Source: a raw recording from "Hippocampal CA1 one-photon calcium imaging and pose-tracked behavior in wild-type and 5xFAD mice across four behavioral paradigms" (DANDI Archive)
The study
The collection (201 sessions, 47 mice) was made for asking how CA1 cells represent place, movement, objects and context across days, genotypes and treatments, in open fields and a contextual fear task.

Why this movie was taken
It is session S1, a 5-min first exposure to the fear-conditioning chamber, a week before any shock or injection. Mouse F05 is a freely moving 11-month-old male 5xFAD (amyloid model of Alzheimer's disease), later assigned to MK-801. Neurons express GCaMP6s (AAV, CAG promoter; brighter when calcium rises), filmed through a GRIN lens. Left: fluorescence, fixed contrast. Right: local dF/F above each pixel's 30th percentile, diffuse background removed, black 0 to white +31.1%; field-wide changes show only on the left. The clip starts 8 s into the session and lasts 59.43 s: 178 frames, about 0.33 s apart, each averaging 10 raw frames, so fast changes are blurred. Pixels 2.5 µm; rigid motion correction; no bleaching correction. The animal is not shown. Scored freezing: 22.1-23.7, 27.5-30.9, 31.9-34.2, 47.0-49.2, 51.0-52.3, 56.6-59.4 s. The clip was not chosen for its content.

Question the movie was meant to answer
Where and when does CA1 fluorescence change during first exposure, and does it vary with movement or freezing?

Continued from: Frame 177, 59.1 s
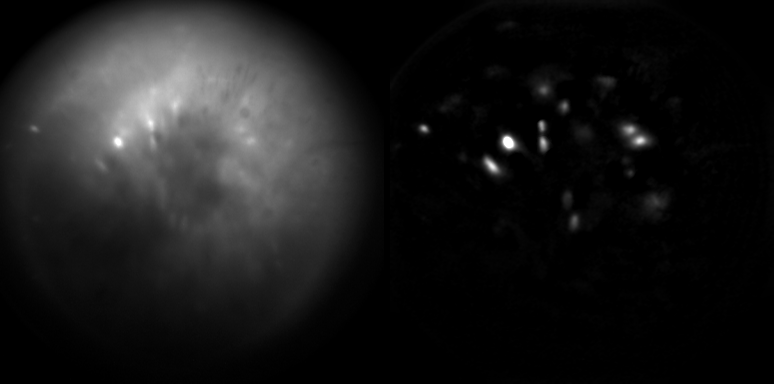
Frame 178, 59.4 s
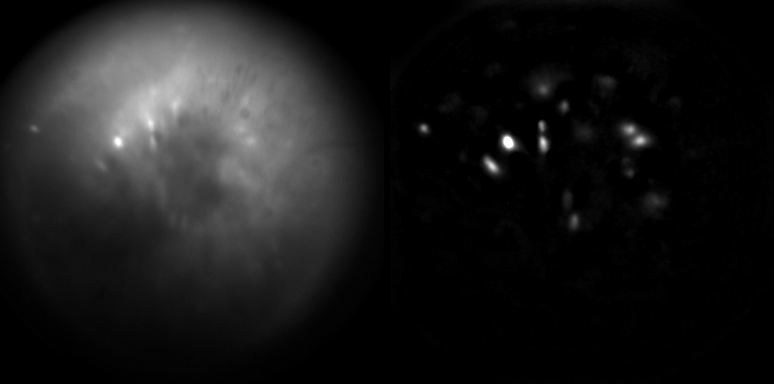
CA1 gains no clear new active cell in this last third of a second, with freezing still scored. The left-edge soma stays at the display ceiling and bright in raw fluorescence. The elongated soma beyond it, the isolated far-left soma and the right-hand pair dim slightly, consistent with calcium clearance after bursts. The lower cell of the touching pair looks marginally brighter, but the change is too small to call renewed firing. GCaMP6s decays too slowly for this interval to separate residual spiking from clearance.

Across the clip, small, changing subsets of cells fired and several fired repeatedly, both in and out of freezing. Onsets around bout ends were not clearly more frequent than chance timing would give, so the apparent clustering there is weak evidence. The raw field followed behaviour more closely: after the first 10 s it was about 3% dimmer during freezing and tended to rise with body motion, without an abrupt switch at every bout edge. Without position or a matched wild-type comparison, place, novelty and amyloid effects remain unresolved.

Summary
CA1 pyramidal cells combine entorhinal and CA3 input under interneuron control. Their bursts admit calcium, which GCaMP6s reports for seconds after the spikes. At 0.0 s a dozen or more spots stood above baseline, but most faded together by about 8.7 s. The whole raw field dimmed by about 13%, probably from bleaching or a settling light source, while several bright somata lost 20–33%, so calcium clearance probably contributed. From 9.4 to 10.7 s several sites lit in staggered order, ending with a very bright soma above the centre that was still fading at 17.8 s. Activity then passed among central neighbours, with two strong somata peaking near 21.5 s, before the first freezing. From 24.8 s a limited set of cells recurred: the lower-left and upper central somata, then the left-edge soma, which was brightest at 28–33 s. From 33.9 to 39.6 s central and right-hand cells joined, together with an elongated soma about 70 µm from the left-edge one that fired again at 41.0, 44.3, 47.0, 50.0, 55.1 and 58.8 s. The left-edge soma returned at 52.0 s, surged at 56.4–56.7 s and stayed bright through 59.4 s of freezing. Most of the field showed no soma-sized transients, and neither uniform silencing nor one synchronous event was visible.

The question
Partly. The movie shows where and when clearly: soma-sized transients concentrate in the central group, the right-hand cluster and a few cells below the centre, on changing subsets (12.4, 36.3, 50.0 and 59.4 s). No consistent link of single cells to freezing is seen. Onsets came before freezing (21.5, 46.0, 56.1 s), within it (22.8, 32.6, 51.7, 58.4 s) and around its end (33.9–35.6, 49.0–50.0, 52.0–52.4 s), and those around bout ends were no more frequent than shifted timings gave. The left-edge soma (17.5, 25.9, 27.5, 52.0 s) and the elongated soma (41.0, 58.4 s) each fired in both states. The diffuse raw signal does vary with behaviour: after the first 10 s it was about 3% dimmer in freezing and rose with the body-motion index (rank correlation about 0.46), for example by about 8% from 34.2 to 37.6 s as movement resumed. That change could be neuronal, blood-related or a motion effect. Without position, place cannot be tested. Slow GCaMP6s decay blurs bout edges, and the opening decline confounds 0–9 s.

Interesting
1. Much of the opening set, including the brightest right-hand somata, did not return, but some sites did: the compact cell (12.1, 16.8 s), the soma above the centre (10.4, 25.9 s) and the touching pair's upper site (44.3, 47.0 s). A new ensemble settling, a changed location, bleaching or a focal shift could produce this partial turnover. In other work, a quarter of CA1 place fields formed on first arrival in a new place, while the mean latency was about four minutes [PMC8775446]. Confidence is low to moderate. Extract cells across all 5 min with bleaching and focus controls, add position, and compare with later sessions.

2. The raw field brightened with body motion. A similar positive correlation appears in five other recordings from this collection (0.42–0.61), including both wild-type mice, so it is not specific to this mouse or genotype. Voltage imaging found most CA1 pyramidal cells firing faster in immobility than in locomotion in a new environment [PMC12517686], so the field signal need not be somatic spiking; neuropil, blood flow and residual motion are alternatives. The association is moderately sure, its cause is not. A calcium-independent reference channel and two-photon imaging would separate them.

3. The neighbours below the centre peaked together at 50.4–50.7 s, but the upper fired alone at 46.0 s and the lower alone at 55.1 s. This suggests partly shared, context-dependent input; light scattered between them cannot be the whole explanation, because each also lit without the other. Confidence is moderate for separate cells and low for shared input. Test with demixed traces, shuffled correlations and two-photon imaging.

